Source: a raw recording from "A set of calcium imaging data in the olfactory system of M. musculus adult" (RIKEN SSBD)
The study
In vivo two-photon GCaMP imaging of the adult mouse olfactory system, from sensory neurons to mitral/tufted (M/T) cells, comparing activity during nasal airflow and during odors at several dilutions.

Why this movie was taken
It is one recording of the odor series, from a living, tracheotomized mouse given jasmone 1:100 (dilution inferred from the file name) under artificial sniffing, one cycle per 0.6 s (inferred). The signal is GCaMP3 (brighter when calcium rises), inferred to be in M/T cell dendrites in olfactory bulb glomeruli. Both panels show the same 509 x 509 µm field. Left: gray fluorescence, lightly smoothed. Right: dF/F against the mean of 48-53 s, blurred; black no change, red +30%, yellow +80%, white +150% or more, blue -25%, cyan -50%. Detector offset is not subtracted. The 88 frames are 0.429 s apart (3-frame running mean), covering 39.9-77.3 s of an 81 s recording. Odor times are not recorded; onset near 55 s is only inferred from sampled trials of the series, and offset is unknown. No motion or bleaching correction; sniffs are not resolved, and fast flicker or banding may be aliasing.

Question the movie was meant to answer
Does fluorescence in this field change around the inferred odor time, and if so where, in which direction and for how long?

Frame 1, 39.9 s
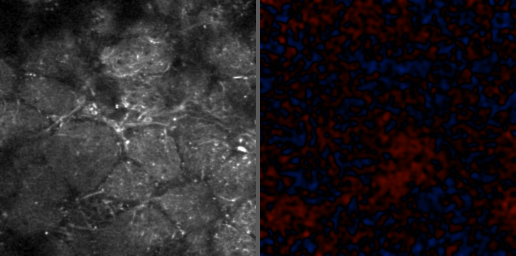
The olfactory bulb is at rest before the inferred odor time, its glomeruli showing only weak, patchy calcium differences. Each rounded territory, roughly 100 µm across, is a glomerulus, filled with the fine GCaMP3-labelled tufts of what are probably mitral and tufted (M/T) cell dendrites. The darker seams should hold unlabelled periglomerular cells, glia and vessels, while the bright branched processes crossing between territories are probably dendritic trunks or other labelled neurites.

From other work, sensory neurons expressing the same odorant receptor send their axons to the same few glomeruli and release glutamate onto M/T tufts. Local interneurons then dampen or sharpen that drive, so an odor can raise calcium in some glomeruli and lower it in others. Airflow alone excites the sensory axons of about half of all glomeruli [reviewed in PMC13116878], so artificial sniffing probably keeps these dendrites partly active, leaving room for decreases as well as increases. Jasmone will test which glomeruli depart from that airflow-driven state.

Now, two adjoining glomeruli just below the central branch point sit about 5% above their 48–53 s reference, coherently across their tufts, and a patch at the lower left is raised by about 4%. This could be ongoing input or network state, aliased sniffing, or slight bleaching; one moment cannot tell a slow change from a brief one. Elsewhere the fine speckle is mostly noise, with no strong glomerular response.

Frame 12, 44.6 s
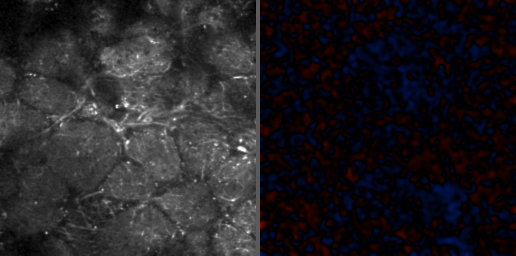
The bulb stays in its airflow-driven resting state, with calcium wandering by no more than about 5% in individual glomeruli and no sustained response anywhere. The two raised glomeruli below the branch point fell back to reference within about a second, so their excess was a brief fluctuation, and bleaching cannot explain so abrupt a loss.

The next glomerulus below them, toward the lower right, is now slightly below its reference. This dip was faint and scattered at first, became clearest near 43.8 s at about 5%, and persists more weakly now. Because it roughly follows one glomerular territory, M/T tufts sharing the same sensory input may briefly have had less excitation or more local inhibition. It remains shallow, however, and incompletely averaged sniff-locked activity or a small focal shift could look similar. The labelled dendrites hold their positions, which argues against large tissue movement. These fluctuations set the level that any jasmone response must exceed.

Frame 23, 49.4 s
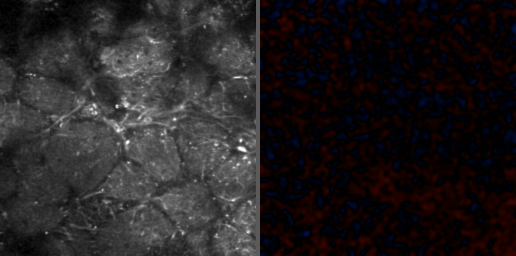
The bulb is still in its airflow-driven resting state, but the small calcium swings are becoming less private to single glomeruli. The lower-right glomerulus stayed dim until about 45.5 s, then its dip dissolved into a faint, field-wide low near 46–47 s. By 48.5 s the tufts of the small glomerulus below the branch point, probably one of the earlier raised pair, rose slightly, as did territories to the right. Now a weak excess spans several lower glomeruli, including the one that had dipped.

A dip that reverses within seconds fits fluctuating drive better than lasting inhibition. Spread across glomerular borders suggests a shared influence, perhaps airflow-locked input or network state, since different receptors feed neighbouring glomeruli. Horizontal banding from sniff aliasing could produce the same pattern. Because these moments belong to the reference period, their deviations are partly flattened, so the calm is not independent evidence of quieter cells.

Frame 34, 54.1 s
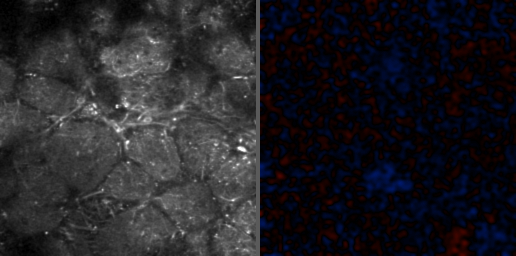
The bulb remains mostly in its airflow-driven state, but its swings are again private to single glomeruli. The shared excess narrowed to the lower-right glomerulus by 50.2 s and was gone by 51.1 s. The small glomerulus below the branch point then fell about 4% below reference on its own, recovered by 51.9 s, and is low again now. Its M/T tufts probably share input that waxes and wanes, although slow aliasing of a sniff-locked rhythm could produce the same swings. Repeated recovery argues against bleaching or sustained inhibition.

At the bottom right, one glomerulus has dimmed by about 3% since about 52.4 s, while a small territory beside it rose from 52.4 s and is now about 4% above reference. These opposite changes could reflect different sensory drive, or lateral inhibition between neighbours, but a local focal shift remains possible. The rise starts before the inferred onset, and the same territory rose by nearly as much near 48 s and then fell back, so it is more likely ongoing activity than an early response to jasmone.

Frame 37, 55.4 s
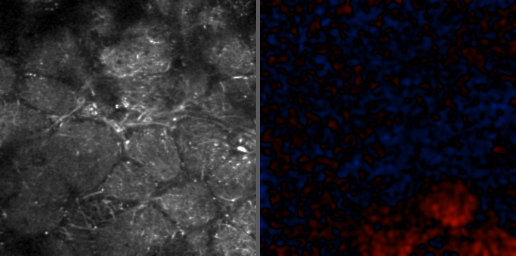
The bulb now makes its first coherent departure from the airflow-driven state, probably as jasmone reaches the nose. The lower-right glomerulus, slightly below reference until 54.9 s, rises to about 8–9% across its tufts within one frame, out to the border. The corner glomerulus at the bottom right, dim until now, rises as much, so its earlier dip was not lasting inhibition, and a weaker rise runs along the bottom edge. Such a sharp outline fits receptor-matched sensory axons releasing glutamate onto the M/T dendrites they share, with calcium entering through glutamate receptors and voltage-gated channels.

The three-frame mean shows only about a third of a step that is just beginning, so the true jump is probably nearer 30%. The small bottom-right territory has not grown beyond 3–5%, which supports ongoing activity there. Most other glomeruli are unchanged or faintly low, too diffusely to claim lateral inhibition.

If lines are scanned top to bottom, an onset mid-frame would show in lower glomeruli first. In another jasmone trial of this field, the central glomerulus joins in this same frame, so the others here may not truly lag.

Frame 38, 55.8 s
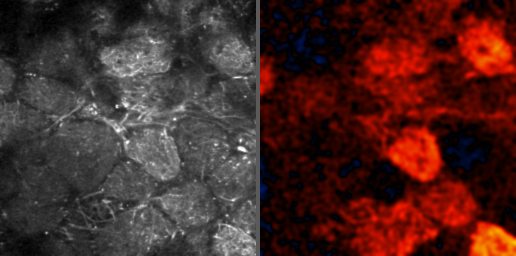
The jasmone response, if the odor has arrived as inferred, now recruits a scattered set of glomeruli, each rising to its own level. The corner glomerulus at the bottom right leads, at about 50% above reference. The one just below and right of the branch point and another at the upper right jump from near reference to roughly 30–35%, while the large upper-central, bottom and left-edge territories reach about 20–25%. A strong stimulus, 1:100, probably engages several receptor types, each driving its own M/T tufts.

The first riser climbs only to about 20%, while the corner glomerulus that rose with it reaches more than twice that, so early onset does not predict strength. The upper glomeruli joining within one frame supports scan timing as part of their apparent lag.

Neurites crossing between territories brighten weakly, by about 20%, perhaps because calcium is rising in dendritic trunks, though out-of-focus signal could add. The glomerulus right of the central responder stays near or slightly below reference, much as before, so it seems unrecruited rather than newly inhibited. The broad left territory changes by only about 4%, arguing against a field-wide brightness artifact.

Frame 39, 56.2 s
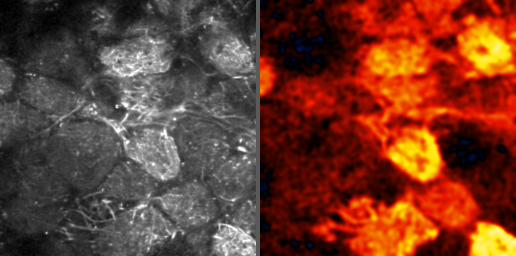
The responding glomeruli climb steeply, as jasmone drives calcium into their M/T tufts faster than it is cleared. The central and upper-right glomeruli now average about 65–75% above reference and the bottom-right corner one about 90%, with the upper-central and bottom ones near 50–55%. The first riser rises from about 20% to 35%, still the weakest of the main responders. Allowing for the three-frame mean, calcium in the central, upper-right and corner tufts has probably already jumped to around 100% within a frame or so. This ramp is therefore largely averaging, and need not mean growing input.

Neurites now stand out sharply, including those arching above the central responder and the curled fibres beside the bottom glomerulus. Such crisp outlines weaken my out-of-focus explanation and favour calcium entry within the processes, perhaps as spikes invade dendritic trunks.

The core of the glomerulus right of the central responder stays at reference, while the broad left one rises coherently by about 10%. Recruitment remains strongly graded, with no deepening suppression, although scattered light from bright neighbours could hide a small decrease.

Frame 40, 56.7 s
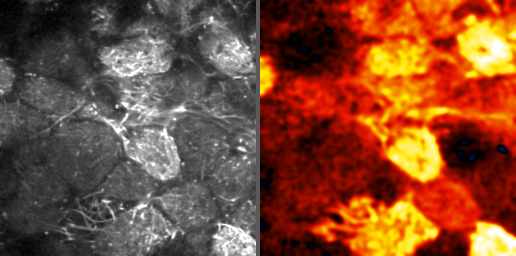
The jasmone-driven M/T tufts approach their peak, and the glomeruli are separating further in strength. The corner and upper-right glomeruli now average roughly 115–125% above reference, the central one about 90%, and the upper-central, bottom and left-edge ones about 70–75%.

The first riser has stopped climbing near 30–35%, perhaps slipping slightly. Indicator lag should stretch every response alike, and so small a signal is unlikely to be saturated. Its plateau therefore points to weak receptor drive, early adaptation or local inhibition, which calcium alone cannot separate.

The arching neurite above the central responder now brightens to about 90%, and the curled fibres rise together with the bottom glomerulus. These fibres probably belong to the responding cells, with calcium entering along their dendrites, although their connections cannot be traced here.

The glomerulus right of the central responder is back at reference or marginally above, so its earlier faint low has gone rather than deepened. The broad left territory sits about 14% above reference and the elongated one left of the branch point nearly 30%. They may be weakly recruited, or may collect out-of-focus light; the spared glomerulus shows that such light is not spread evenly.

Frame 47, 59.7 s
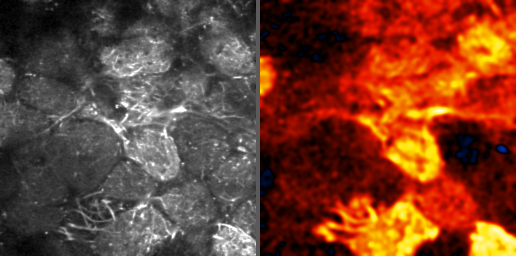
The jasmone response peaks near 57 s and then fades at a different pace in each glomerulus, so calcium clearance is now outrunning entry in many M/T tufts. The upper-central glomerulus falls from about 75% to just under 40%, the upper-right one from about 120% to 65–70%, the central one from 90% to under 70%, and the corner one from about 125% to just under 100%. The bottom glomerulus with its curled fibres barely drops, and the first riser holds near 30%. Such uneven decay argues against bleaching or one shared indicator time course. It fits receptor-specific adaptation or differing local inhibition, though odor offset is unknown.

A small territory between the upper-central and upper-right glomeruli instead climbs to about 60%, and the arching neurite to nearly 120%, suggesting slower drive or release from inhibition.

The elongated glomerulus left of the branch point loses half of its weak rise, while the thin neurite below it stays raised, supporting calcium within that process. The clearest decrease is in a bright, cell-body-sized profile near the right edge, which falls about 10% below reference by 58 s. It is probably a labelled cell held down by local inhibition or reduced airflow drive. The glomerulus right of the central responder stays within about 2% of reference.

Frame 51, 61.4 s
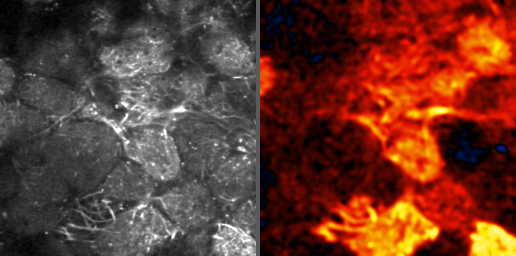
The jasmone response keeps running down slowly and unevenly, probably because the odor still drives some M/T tufts while adaptation or local inhibition trims others. The central and upper-right glomeruli sink from nearly 70% to about 50% above reference, and the left-edge one fades to under 40%. The corner glomerulus stays near 90%, and the bottom one with its curled fibres near 55–60%. From other work, GCaMP3-generation indicators lose fluorescence at 1–5 per second once calcium falls [PMC4630588], so this gentle slope suggests weakening input rather than abrupt odor removal. In GCaMP2 mice, reduced glomerular responses after a 30 s odor were traced to sensory-neuron adaptation [PMC4585128], which could act here too.

The small late territory now slips as well, so its climb was only a delay. The arching neurite stays above 100% while the central glomerulus beneath it dims, so it may belong to other cells. The thin neurite at left is now fading.

Right of the central responder, the core of the spared glomerulus lies about 3% below reference, no deeper than resting swings, so suppression there is only a possibility. The bright profile near the right edge stays about 10% low, a stronger case for a decrease.

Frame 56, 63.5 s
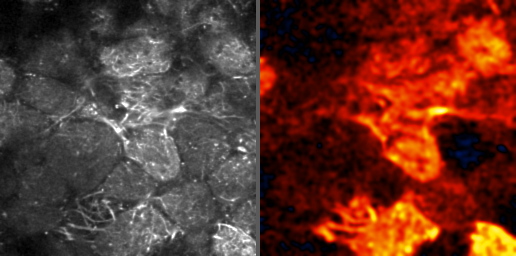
The jasmone response keeps running down gently, including in the holdouts, so the M/T tufts are probably still driven but less strongly. The bottom glomerulus and its curled fibres, which had lagged, ease to roughly 50–55% above reference. The central and upper-right glomeruli slip to about 45–50%, and the corner one stays strongest near 75%. No glomerulus drops abruptly, so an odor offset still cannot be picked out.

The first riser, steady near 30% until about 60 s, has sunk gradually to about 15%. Weak but lasting receptor drive explains that course better than the early adaptation I offered, though steady local inhibition remains possible. The arching neurite stays near 100%, still outlasting the central glomerulus.

The core of the glomerulus right of the central responder holds about 3% low. Its steadiness hints at weak suppression of those tufts, but the dip is within resting swings and does not fill the territory. The bright profile near the right edge climbs back from about 10% low to about 4% low, so its decrease relaxes while the excitation of its neighbours continues.

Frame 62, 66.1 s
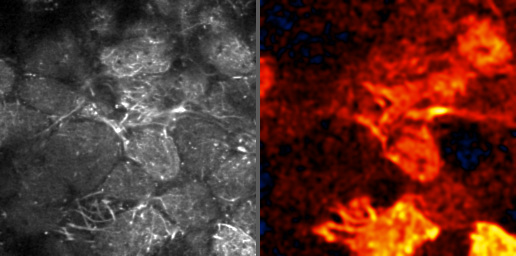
The jasmone response now separates into M/T tufts that keep running down and tufts that have settled onto a plateau. The central glomerulus eases to about 35% above reference, the upper-right one to just over 40%, and the upper-central one to roughly 20%. The bottom glomerulus with its curled fibres holds near 45–55%, and the corner one near 75%, so their decline has levelled off.

About 11 s after the first rise, plateaus this high need ongoing calcium entry, so the odor is probably still present, or clearing only slowly from the nose. The different slopes could come from receptor-specific adaptation in the sensory neurons or from local inhibition. A slow focal tilt between upper and lower tissue could add to them, but the labelled processes have shifted by only about half a micrometre, and the arching neurite, which lies among the fading glomeruli, stays near 100%.

The core of the glomerulus right of the central responder stays about 3% low, neither deepening nor recovering, while the bright profile near the right edge is back at reference.

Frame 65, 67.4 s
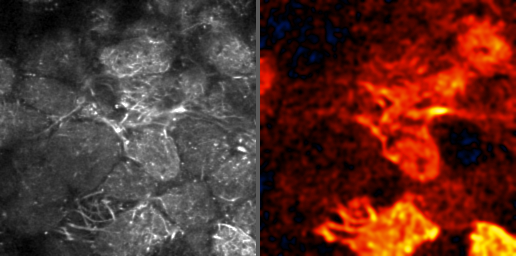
The jasmone response holds close to its plateau, so calcium entry still nearly balances clearance in the strongest M/T tufts. The corner glomerulus stays near 70% above reference, and the bottom one with its curled fibres near 45–50%. The central and upper-right glomeruli ease by a few percent at most, to about 33% and 38%, little more than flicker. About 12 s after the first rise there is no abrupt, shared fall, so the odor probably still reaches the nose.

The thin continuation of the arching neurite toward the right edge slips from about 27% to 22%, while its thick segment stays near 80–100%. Calcium may be declining in that branch as less activity spreads along it, but so small a change in such a thin process could also be noise or a slight shift in focus.

The broad left territory keeps a weak, steady rise of about 6%, so it is not simply flickering around reference; slight recruitment or stray light could hold it there. The core of the glomerulus right of the central responder is only about 1% low, so any suppression there is slight and may be easing.

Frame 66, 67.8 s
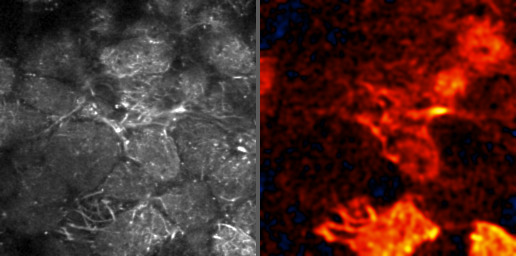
The jasmone response now falls in nearly every responding glomerulus at once, so its M/T tufts are probably losing a shared drive, as they would when the odor leaves the nose. The central glomerulus drops from about 33% to 20% above reference, the upper-central one from nearly 20% to 10%, and the upper-right one from 38% to 30%. The corner glomerulus falls from 70% to 55% and the bottom one from about 50% to the low 40s, so the plateaus end together. The first riser sinks to about 6%, and the small glomerulus below the branch point to reference.

This is the first step larger than the frame-to-frame flicker of the last several seconds, and it reaches glomeruli with very different histories, which favours odor removal over local adaptation. The broad left territory halves its weak rise too, so sniff aliasing or a field-wide fluctuation could contribute. The arching neurite eases from near 100% to about 85%, and the small late territory barely changes.

The core of the glomerulus right of the central responder moves from slightly below to slightly above reference even as its neighbours dim, opposite to what dwindling scattered light would do. The change is only about 2%, so release from suppression is a guess.

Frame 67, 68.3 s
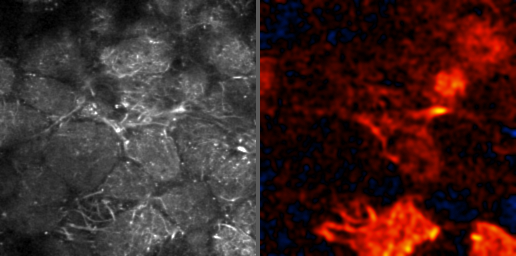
The jasmone response keeps collapsing across the responding glomeruli, so the M/T tufts are losing the drive they share, most simply because the odor is leaving the nose. The upper-right glomerulus falls to about 20% above reference and the central one to about 12%. The corner glomerulus drops from about 55% to 34%, and the bottom one from the low 40s to 30–35%. The last step down therefore continues as a broad decline, with the broad left territory's weak rise almost gone as well.

The small late territory loses least, staying near 35–40%, and the arching neurite drops to about 50–60%. The late territory's cells may clear calcium more slowly, or still be driven.

The first riser reaches its reference, with patches just below. That is no more than loss of excitation would produce, so it is too early to claim an undershoot. The glomerulus right of the central responder rises to about 2–3% above reference, and the bright profile near the right edge to nearly 10% above. These cells gain calcium as the rest lose it, perhaps released from inhibition.

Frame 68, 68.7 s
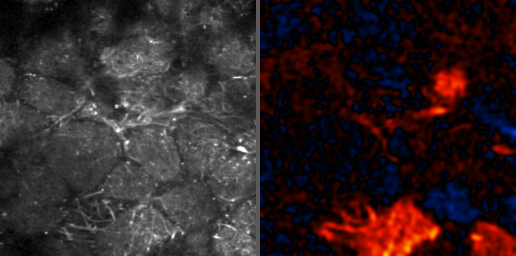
The jasmone response has now largely gone from the upper and central field, so these M/T tufts have probably lost their odor drive. The upper-right glomerulus falls from about 20% to within 3% of reference, the central and upper-central ones reach reference, and the left-edge response fades. After some 11 s of gentle decline, so quick a shared fall favours odor removal. The corner glomerulus drops to just under 20%, while the bottom one and the small late territory hold near 30%. Their receptors may stay active longer, or their tufts clear calcium more slowly. The arching neurite drops to about 30–35%, so it does not escape the decline.

The first riser sinks about 5–6% below reference across much of its territory. That coherent shape makes noise less likely and would fit lingering inhibition or reduced airflow drive, though it dipped almost as far at rest.

The bright profile near the right edge, low early in the response, jumps to nearly 20% above reference just as the others collapse, while a fibre beside it falls below. The tissue does not shift at this moment, and two other jasmone trials show the same pair, so this looks like an off response. Some juxtaglomerular neurons raise calcium at odor offset in other work [PMC3578271].

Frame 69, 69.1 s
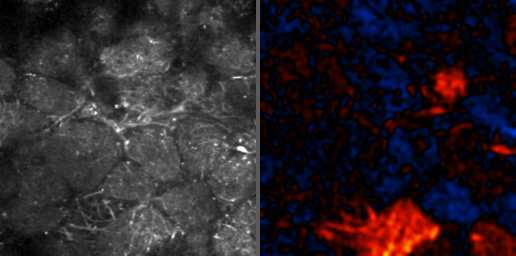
The upper and central M/T tufts have now lost their jasmone excitation and are settling at or just below their pre-odor level. The central and upper-right glomeruli are about 2–3% below reference, no deeper than resting swings. A territory at the top edge above the upper-central glomerulus, and the first riser, are lower, by about 6–7%. These may be the start of a post-odor undershoot, from lingering local inhibition or sensory neurons that answer airflow less after jasmone, though bleaching or slight focal drift could also produce so shallow a low.

The arching neurite falls to roughly 15–20%, so its calcium clears quickly once drive is lost. The corner glomerulus slides to about 10%, while its bottom neighbour with the curled fibres holds near 25%, so even the late holdouts differ in persistence.

Right of the central responder, tufts sit within 2% of reference. The bright profile near the right edge climbs to about 25% above reference, and the neurite bands beside it dip further, still without any measurable shift of the tissue. An off response in a labelled cell therefore remains the better reading than displacement.

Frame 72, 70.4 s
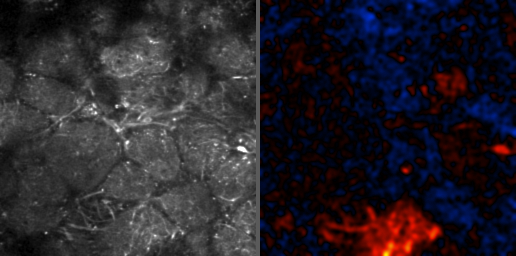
The jasmone response now survives clearly in only one glomerulus, so most M/T tufts have lost their odor drive. The corner glomerulus reaches reference by 70.0 s and is now about 3% below, the arching neurite has all but vanished, and the small late territory fades to about 10%. The bottom glomerulus still averages about 20% above reference, with its brightest tufts near 50%, and its curled fibres about 10%. Because its neighbour clears within about 2 s of the shared fall, GCaMP3 lag alone cannot explain this; its receptor may still be engaged by residual odor, or its tufts may sustain their own activity.

The bright profile near the right edge plateaus at about 27% above reference. Its gain outlasts the collapse of the other responses by more than a second, as expected if offset itself drives or releases the cell.

Right of the central responder, the glomerulus rises coherently to about 4% above reference at 70.0 s, then partly fades. A small rebound is possible, but this barely exceeds its resting swings.

The central and upper-central lows stay within about 3%, the top-edge territory remains about 7% low, and the first riser's low becomes shallower in the last frame.

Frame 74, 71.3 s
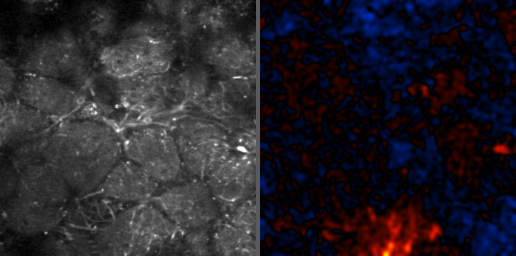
The last jasmone-driven M/T tufts are now losing calcium too, though gradually. The bottom glomerulus slips from about 18% to 11–13% above reference, with a stronger core near 25% at the lower edge. Its curled fibres, which had tracked it closely, are down to about 5%, perhaps because thin processes clear calcium sooner or activity no longer spreads along them. The small late territory also thins to about 5%.

An undershoot seems to follow each glomerulus's own loss of excitation: the corner glomerulus is about 7% below reference by 71.3 s, a little over a second after reaching it, while the first riser's earlier low becomes shallower and patchy. Such staggered dip and recovery fits transient inhibition or post-odor adaptation better than bleaching, although the top-edge low has not recovered.

Right of the central responder, the weak rise persists across the territory at about 3%, close to resting swings. The bright profile near the right edge holds about 25% above reference, so its off response is sustained for at least two seconds.

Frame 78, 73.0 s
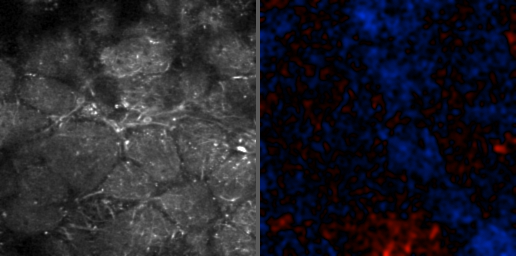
The undershoot is now settling into M/T tufts that jasmone had excited, while the last response runs out. The central glomerulus, only patchily low before, is about 6% below reference throughout its territory by 73.0 s, and the corner glomerulus reaches about 10% below. The first riser also sinks again to about 5% low as a coherent territory from about 72 s, so the recovery I reported there was premature, and my staggered dip-and-recovery argument weakens.

Bleaching still fits poorly: the low stops sharply at the central glomerulus's border, and the broad left territory stays within 1% of reference. Weaker airflow responses in adapted sensory neurons, or lingering local inhibition, could explain such glomerular outlines, though the first riser dipped as far before odor.

The bottom glomerulus fades to roughly 5% above reference, with a core near 10%, still outlasting its neighbours, and the small late territory reaches reference. The bright profile near the right edge declines to about 18%, so its off response is also decaying, over seconds. Right of the central responder, the weak rise breaks up, so any rebound was brief, or it was an ordinary resting swing.

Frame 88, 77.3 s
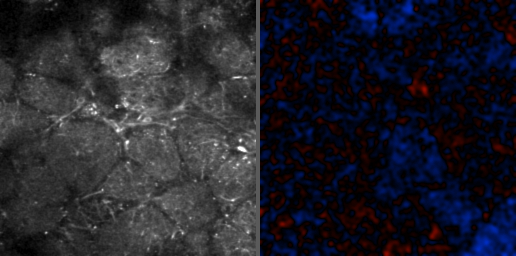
The bulb is nearly back to its airflow-driven state, but several M/T tufts have not regained their pre-odor level. The bottom glomerulus, the last responder, stays faintly above reference until about 77 s and now averages reference with only scattered patches, so its gradual decline probably reflects dwindling drive.

The undershoot lasts. The corner glomerulus stays about 10% low and the central one about 5% low up to its border, while the upper-central low thins to about 2% and the top-edge one persists. Two other jasmone trials end with the same glomeruli low by similar amounts, and the broad left territory stays at reference. Weaker airflow responses after adaptation, or lingering inhibition, fit this better than uniform bleaching, though focal drift could contribute.

The bright profile near the right edge decays from about 17% to 8% above reference, so its off response lasts nearly as long as the undershoot has been visible. Right of the central responder, the weak rises near 74–76 s are only about 2%, resting swings rather than rebound. A small paired focus below the upper-central glomerulus, weakly raised after the collapse and lost near 73 s, returns from 74.3 s to peaks of about 15–20%, perhaps local activity in a few neurites. The recording ends before full recovery can be judged.

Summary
In this olfactory bulb, labelled dendrites, probably M/T tufts, fill glomeruli. From other work, each glomerulus pools sensory axons expressing one receptor, and local interneurons shape that drive. Before about 55 s, the glomeruli show only wandering calcium changes of about 5% or less, probably under ongoing airflow. At 55.4 s two lower glomeruli rise, and by 55.8 s a scattered set has joined, each to its own level. Much of the ramp is three-frame averaging; the strongest probably jump within a frame or so. The response peaks near 57 s, at roughly 35% above reference in the weakest main responder and about 120% in the strongest. It then runs down unevenly for about 10 s, while a small territory between the upper-central and upper-right glomeruli peaks late, near 60 s. From 67.8 s all main responders fall together and most reach reference by 70 s, probably as the odor leaves. The bottom glomerulus fades more slowly, staying above 10% until about 72 s. A bright, cell-sized profile near the right edge does the reverse, dipping early and rising about 27% at the collapse. Several responders then fall about 5–10% below reference, and the central and corner ones remain low at the end.

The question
Fluorescence clearly changes around the inferred odor time. It rises in the central, upper-right, upper-central, left-edge, bottom and corner glomeruli and in crossing neurites (55.8 and 63.5 s). Most increases last about 12–13 s, and the bottom one about 16 s above 10%. The response is graded: the broad left territory gains only about 14% at most, possibly stray light, and the glomerulus right of the central responder stays within about 3% of reference over most of the response, so suppression there is not established. Firmer decreases are the right-edge profile's dip of about 10% (58–61 s) and the late lows in the corner and central glomeruli (77.3 s). Two other jasmone trials repeat the onset near 55.4 s, the fall from about 67.8 s, the late lows, and the profile's dip and later rise. These changes are therefore locked to the stimulus protocol rather than spontaneous, and bleaching or chance movement explains them poorly. With no recorded odor times or blank trial, separating jasmone from solvent or airflow switching remains an inference.

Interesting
1. The right-edge profile may be a cell that jasmone inhibits and its removal excites. It rises as others collapse (68.7 s), without tissue shift, and in all three trials. Juxtaglomerular neurons with off responses are known [PMC3578271]. Confidence is moderate; its cell type is unknown. Varying the odor duration and labelling interneurons would test it.

2. The bottom glomerulus keeps its calcium raised after the corner one has cleared, again in all three trials. This could mean a lasting receptor response or sustained local activity. The difference is clear; its cause is not. Imaging sensory axon terminals and tufts together, with timed odor offset, would separate these.

3. The central and corner glomeruli sink below reference after responding, with outlines matching their territories. Their airflow-driven input may be adapted, or inhibition may linger. Confidence is fairly high that the low is biological, because it repeats across trials. Longer recordings, blank trials, stopping the airflow after odor and local GABA receptor block would test this.

